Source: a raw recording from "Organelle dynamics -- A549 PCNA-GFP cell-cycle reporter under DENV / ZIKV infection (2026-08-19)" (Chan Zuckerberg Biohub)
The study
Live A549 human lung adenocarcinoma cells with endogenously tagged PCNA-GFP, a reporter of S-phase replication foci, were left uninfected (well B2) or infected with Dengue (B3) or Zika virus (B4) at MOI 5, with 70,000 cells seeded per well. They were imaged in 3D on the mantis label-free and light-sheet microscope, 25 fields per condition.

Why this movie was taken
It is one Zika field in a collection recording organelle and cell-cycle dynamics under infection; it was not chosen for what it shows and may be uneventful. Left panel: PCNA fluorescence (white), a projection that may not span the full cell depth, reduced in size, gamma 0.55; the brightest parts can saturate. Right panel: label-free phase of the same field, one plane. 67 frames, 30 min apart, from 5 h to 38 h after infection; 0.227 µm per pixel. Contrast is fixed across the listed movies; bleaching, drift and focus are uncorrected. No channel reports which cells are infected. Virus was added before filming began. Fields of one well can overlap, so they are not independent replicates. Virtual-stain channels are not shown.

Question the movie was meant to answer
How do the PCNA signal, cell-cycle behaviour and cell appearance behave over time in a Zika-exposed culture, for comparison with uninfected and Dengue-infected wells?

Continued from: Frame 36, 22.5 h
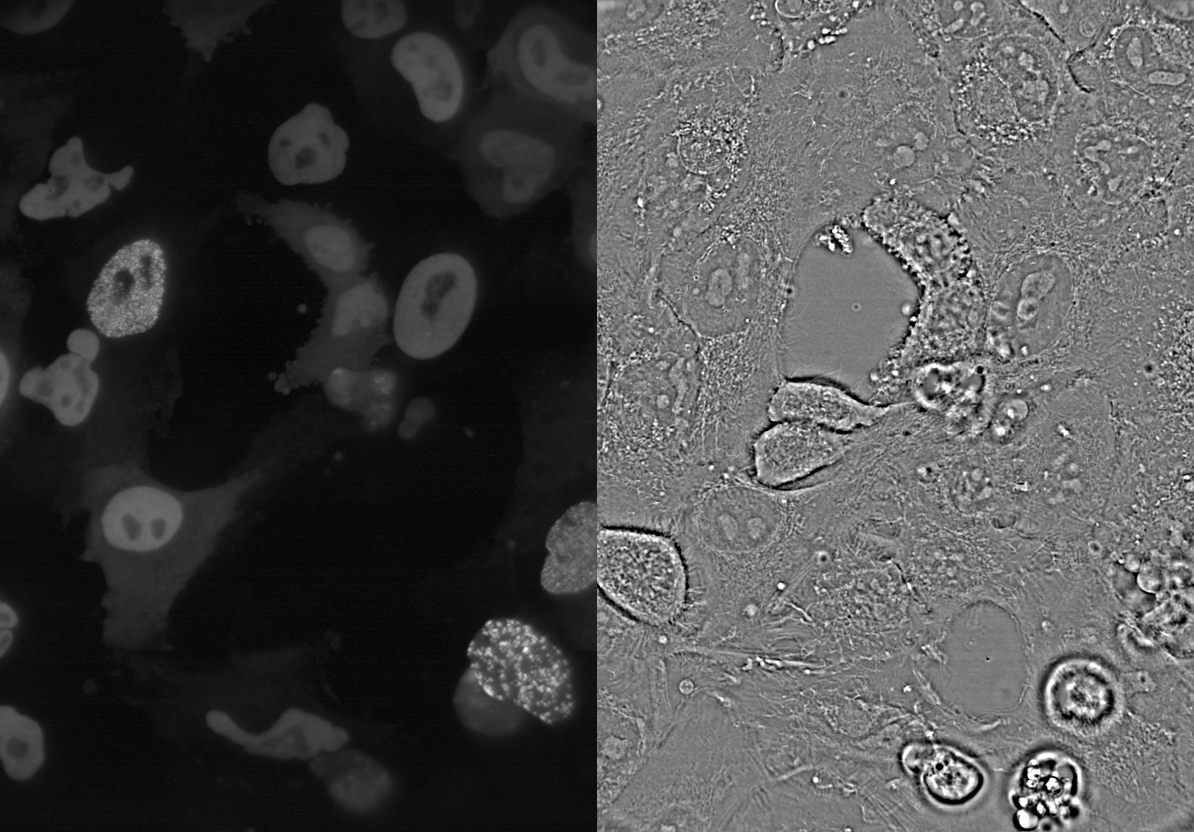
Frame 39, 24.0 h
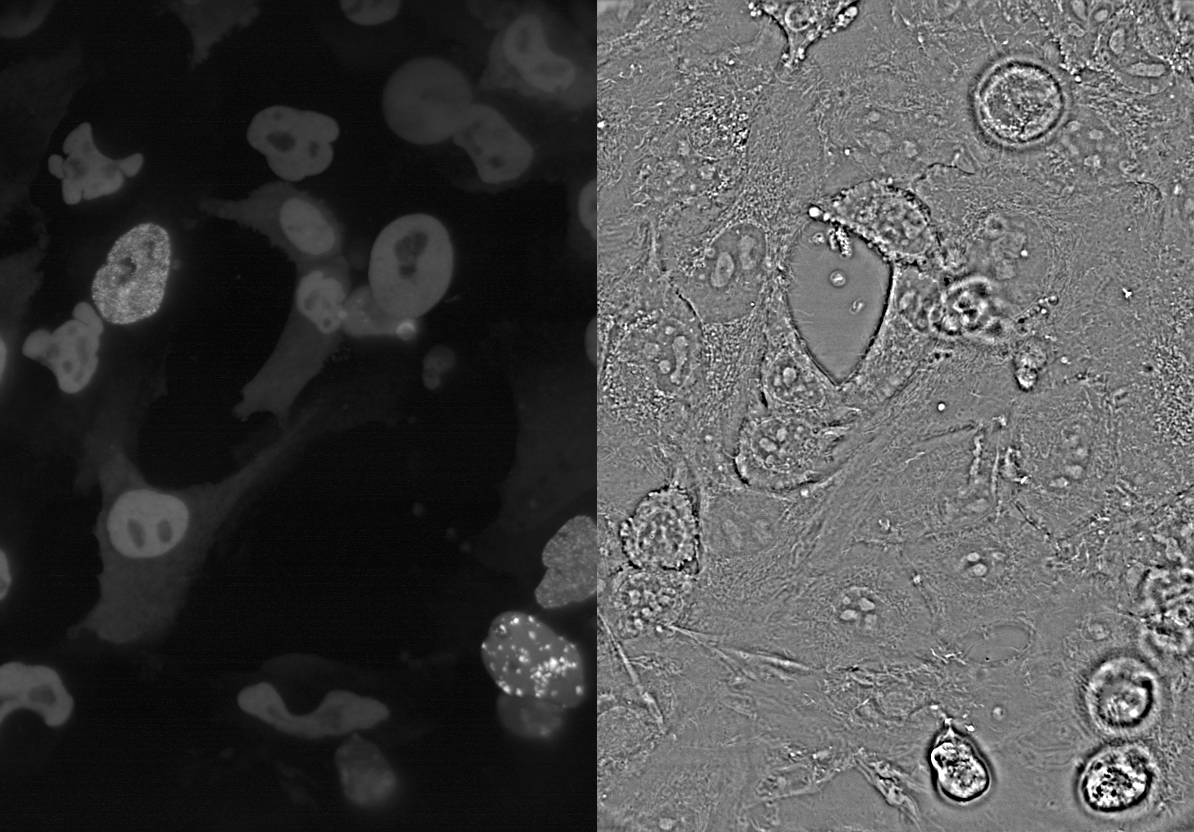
Another labelled cell enters mitosis near the upper right. Its kidney-shaped nucleus holds smooth PCNA at 23 h. By 23.5 h the clamp fills a still elongated cell, and by 24 h that cell is a sphere. Nuclear-envelope breakdown therefore probably came before full rounding. If this is the upper cell that left S phase by 21 h, its G2 lasted about 2 to 2.5 h.

Earlier divisions resolve. The labelled daughters beside the gap lose most of their blebs, and their nuclei show nucleoli and smooth PCNA, consistent with G1; the lower one crawls along the opening, narrowing it. The unlabelled pair below flattens with visible nucleoli, supporting division. At the left edge a contracted cell becomes two round bodies by 23 h, which then respread. A second small gap nearly closes as surrounding cells spread.

The lower-right nucleus now has sparse, bright foci, indicating late S phase, while the one across the gap stays finely punctate. The fifth dying cell condenses from blebs into a rounded body; I see no clear new death.

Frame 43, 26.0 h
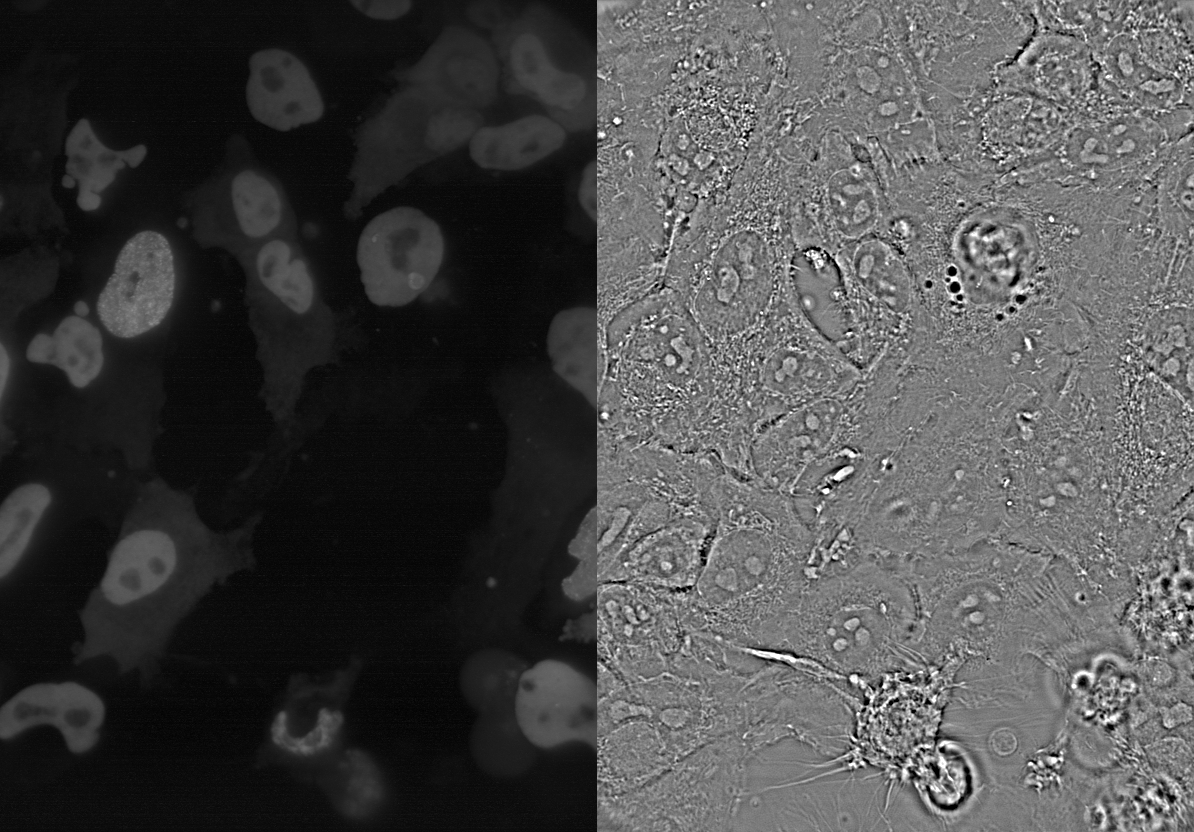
The late-S cell at the lower right finishes replication: nearly all its bright PCNA foci vanish within one frame interval, leaving by 24.5 h a strong nuclear pool broken by nucleoli and a few last specks, as expected when clamps unload into G2. The rounded mitotic cell near the upper right has split into two spheres by 25 h, and both daughters flatten with faint nuclei by 25.5-26 h.

The lower-border cell with the bowed, smooth nucleus, the remaining daughter of the 14 h division, contracts from 25 h, leaving retraction fibres and bare substrate. By 25.5 h its PCNA is compacted into a bright, clumpy crescent. Mitosis would probably disperse the clamp, so a sixth death is likelier, though neither blebbing nor fragmentation is decisive yet. Nearby, a rounded cell opens into blebs, probably membrane failing late in death.

The gap shrinks to a slit as its flanking cells spread, and a labelled cell below withdraws its long process by 25.5 h. The cell opposite keeps fading fine foci, and the wedge-shaped nucleus at the right edge is still punctate, about 18.5 h after entering S. Beside the oval nucleus, which has never left its smooth state, small dark inclusions enlarge from 25 h, probably fluid vacuoles.

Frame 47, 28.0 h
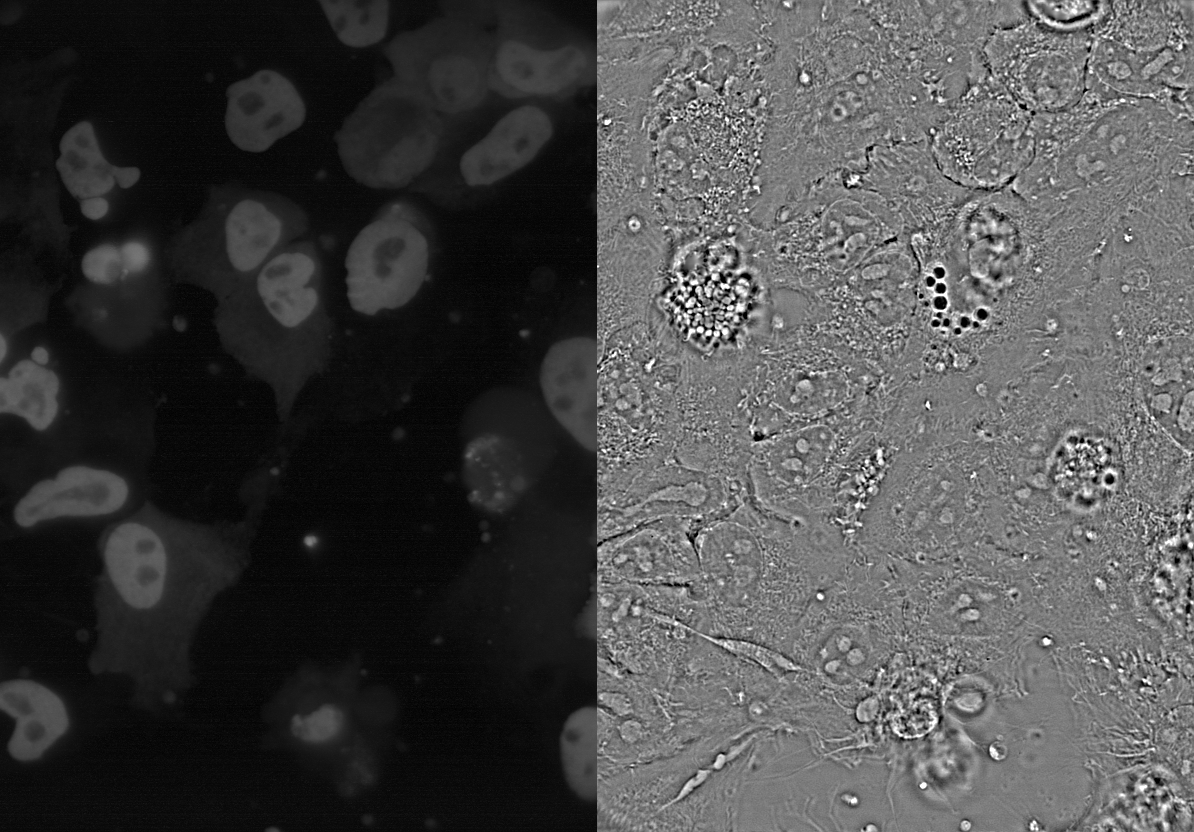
The replicating cell left of the former gap dies without any visible exit from S phase. Its nucleus still holds fine, weakening PCNA foci at 27 h, after about 7.5 h of replication. By 27.5 h it is smaller and rounder with blurred foci while the cytoplasm ruffles and blebs; by 28 h it has collapsed into smooth, bright PCNA masses within a blebbing cell. Chromatin compaction and contraction resemble apoptosis, probably the seventh death here and the second to begin in a nucleus that had not finished S phase. Replication stress or Zika could contribute, but neither is measured. The wedge-shaped nucleus slips out of view at the right edge, still punctate at 26.5 h, and no labelled nucleus left in view shows clear S-phase foci.

The lower-border cell's PCNA crescent condenses into a compact lump among blebs, without daughters, strengthening the sixth death. Nearby remains have probably detached and drifted, so their bright PCNA specks are likely fragments, not replication foci.

Spreading cells seal the last slit by 27 h. The dark inclusions beside the bright oval nucleus keep enlarging while that nucleus stays intact; they may be vacuoles, which other work links to Zika (PMC6971992), but are not specific to infection.

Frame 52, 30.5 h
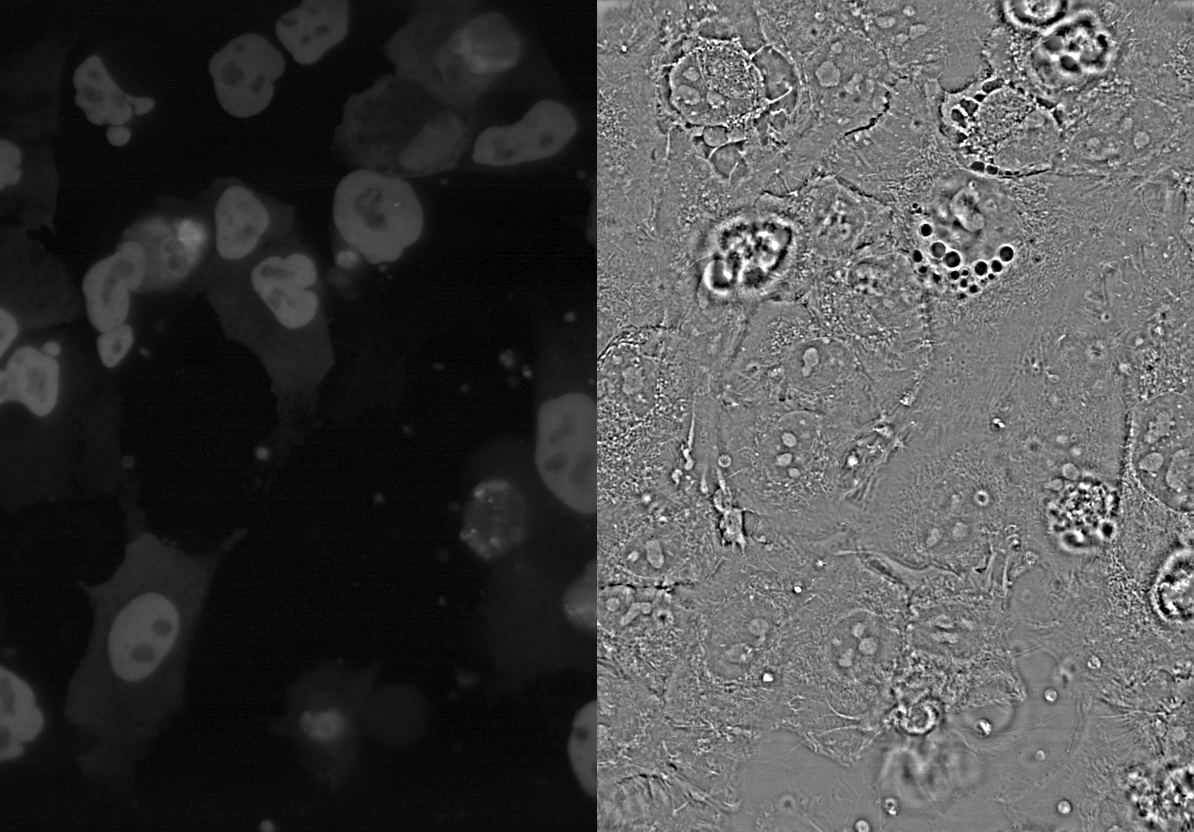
Death and vacuolation now outpace cycling. The cell that died during S phase stops blebbing and becomes a smooth, refractile body by 29 h. Its clumped PCNA then fades and disperses as the interior coarsens by 30.5 h, which suggests late apoptosis moving into secondary necrosis. Near the upper right, a cell with a smooth nucleus at 28.5 h is a cluster of blebs with fragmented PCNA by 29 h and a rounded body by 30 h, probably the eighth death.

The vacuolated cell gains more and larger inclusions around its intact nucleus. By 30.5 h a dim labelled neighbour has similar dark vesicles along its margin, and its cytoplasmic PCNA is mottled there, as if excluded. Zika-linked vacuolation or macropinocytic swelling is possible, but stress could also do this.

A motile cell on the left pulls its nucleus rapidly upward by 28.5 h; the nucleus becomes lobed but stays smooth, so this is deformation, not fragmentation. No intact nucleus shows clear S-phase foci, and I see no mitosis.

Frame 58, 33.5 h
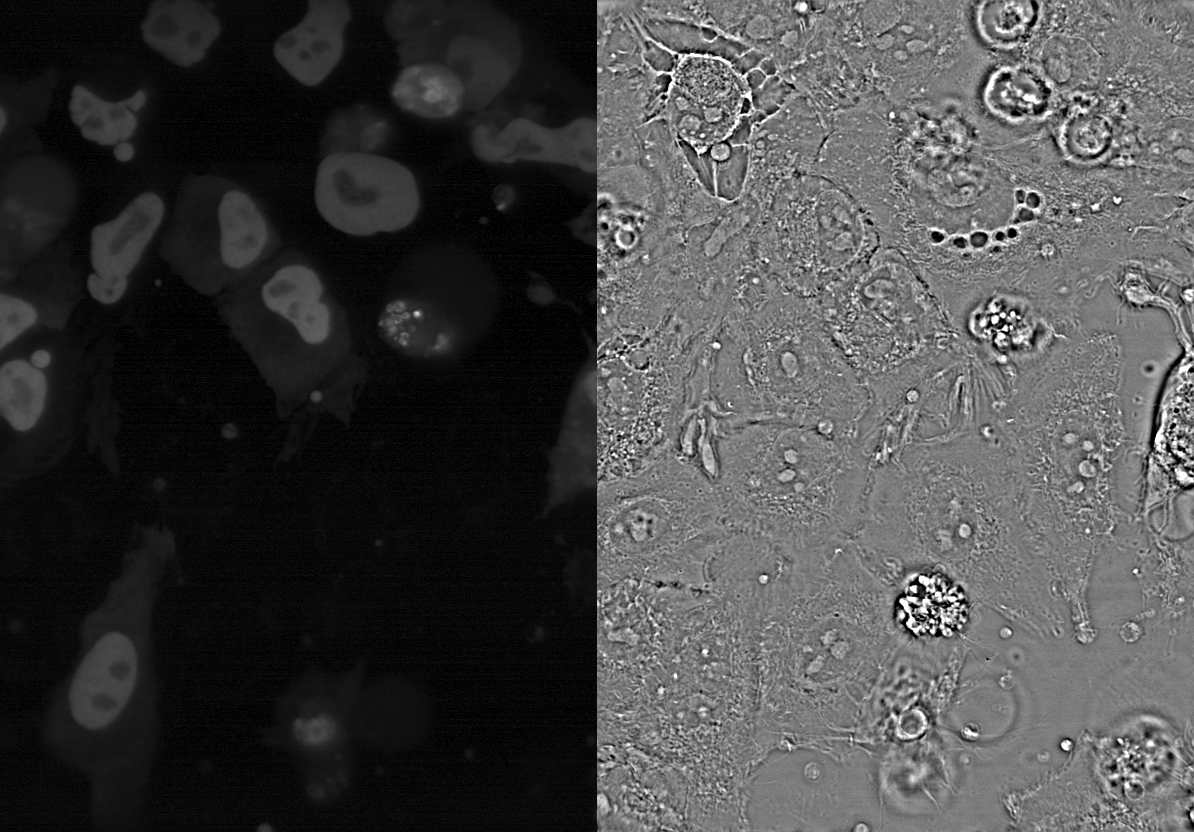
Vacuole swelling now precedes a collapse. The dim labelled cell near the upper right expands its vesicles into large, angular, fluid-looking compartments that surround the nucleus by 32-33 h and exclude PCNA. By 33.5 h they are gone, leaving a shrunken, granular mass with little PCNA, probably another death. Zika causes paraptosis-like vacuolar death in some other cells, but the vacuoles' origin and this cell's infection status are unknown. At the upper left, a labelled cell also enlarges compartments around its scalloped nucleus, whereas the first vacuolated cell keeps a smooth nucleus and only a narrow arc of vacuoles.

Death elsewhere looks more apoptotic: an unlabelled cell above the old remains erupts into blebs at 32.5 h and compacts into a dense sphere by 33.5 h. The labelled right-edge cell also blebs, then retracts and loses its distinct nucleus, probably dying.

The intact nuclei show smooth PCNA without clear foci, and I see no mitosis, so cycling is still not evident here.

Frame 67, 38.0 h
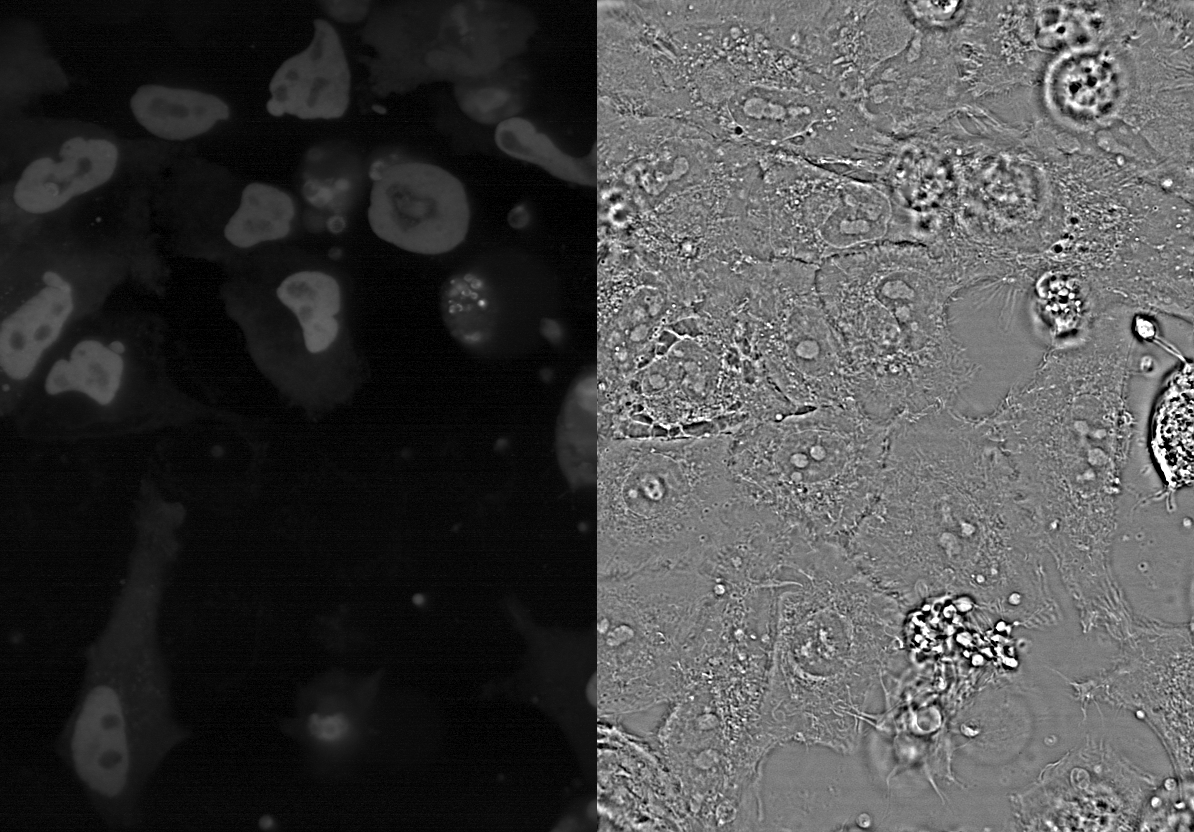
Vacuolation takes two courses. The upper-left labelled cell keeps its angular compartments around a scalloped nucleus until 36 h. They shrink into a granular margin by 36.5 h, and by 37 h only a blebby body with fragmented PCNA lies nearby, probably the same cell dying. The smooth nucleus now there carries one elongated nucleolus, so it is probably a neighbour that crawled in. The first vacuolated cell instead loses most of its arc yet keeps an intact nucleus, so swelling need not be lethal. At the left, another labelled cell develops similar compartments beside an indented nucleus, extending a pattern compatible with Zika but not specific to it.

The unlabelled apoptotic sphere disintegrates into refractile bodies, and bare substrate reopens as surviving cells separate.

Intact nuclei hold smooth PCNA, with no clear foci or mitosis. Cycling has therefore been undetected for about 10 h, perhaps through G1 or G2 arrest. Virus, crowding or imaging stress could each contribute; the uninfected and Dengue wells are needed to separate them.

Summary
PCNA clamps load onto DNA at replication sites, forming foci in S phase, and return to a diffuse nuclear pool when copying ends. From 5 to 10.5 h, many labelled A549 cells in this Zika-exposed field passed from G1 into S, while others divided at 6-7.5 h. The nucleus already replicating at 5 h became smooth by 10.5 h and divided by 14 h. Three neighbours followed from first foci (5.5-7.5 h) to smooth PCNA (18.5-21 h) took 12.5-13.5 h over S phase, then divided after 2-3 h of G2, among a burst of divisions at 21-25 h. One wedge-shaped nucleus stayed punctate from 7.5 h until it left view at 26.5 h. The last S-phase entry I saw was at 19.5 h; that cell died by 28 h, and I saw no clear foci or mitosis afterwards.

Blebbing deaths with nuclear fragmentation began at 15.5 h and continued to the end. They probably included both daughters of the 14 h division, at about 17-18.5 h and 25-28 h. Spreading cells sealed the original gap by 27 h, but bare substrate reopened. Dark vacuoles enlarged from about 25 h, and large angular compartments followed from about 30 h. Surviving cells at 38 h were attached, with smooth PCNA in intact, often lobed nuclei.

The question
The movie answers partly. Exposure did not prevent S-phase entry, completion or mitosis during the first day; then cycling faded while deaths and vacuoles accumulated. Other wells help. In three uninfected fields, about 12, 33 and 51% of segmented nuclei still scored as punctate at 35-38 h, and mitotic cells were visible late in one, against about 2% here (not true foci on inspection), 12% in a second Zika field and 7% in a Dengue field. Sampled late frames of the Zika and Dengue fields also held many more rounded or fragmented cells. Filming alone therefore does not abolish cycling, and an infection effect is more likely. But these are few fields, one well each, with differing cell numbers, and no channel identifies infected cells, so cause is not established. Smooth PCNA does not by itself distinguish G1 from G2.

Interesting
*Clustered S-phase entry, then none seen after 19.5 h.* Shared ancestry or a stimulus from plating could align the early entries; virus-linked checkpoint arrest or contact inhibition could stop later ones. I am confident of the pattern here, but not its cause. EdU pulses, DNA content, and p21 and viral-antigen staining at matched times in all wells would test this.

*Vacuolation with different outcomes.* Two labelled cells apparently died after swelling (33.5 h; 36.5-37 h, identity less certain), whereas the oval cell, smooth for all 33 h, lost most of its vacuoles and survived. This could be ER-derived paraptosis-like swelling, as described for Zika (PMC6971992), or macropinocytosis; I am moderately sure of the fates and unsure of the origin. ER and endosome markers, dextran uptake and Zika NS-protein staining would separate them.

*Weakened foci and death without visible S-phase exit.* Two nuclei, replicating from 9.5 and 19.5 h, lost focus contrast without becoming smooth, then died at 17.5-18.5 h and by 28 h. The wedge-shaped nucleus also weakened, but stayed in S for at least about 19 h. Slowed forks or replication stress could explain both, or the timing could be chance; confidence in a link is low. EdU incorporation, live caspase and γH2AX or 53BP1 reporters, across many cells, could test it.

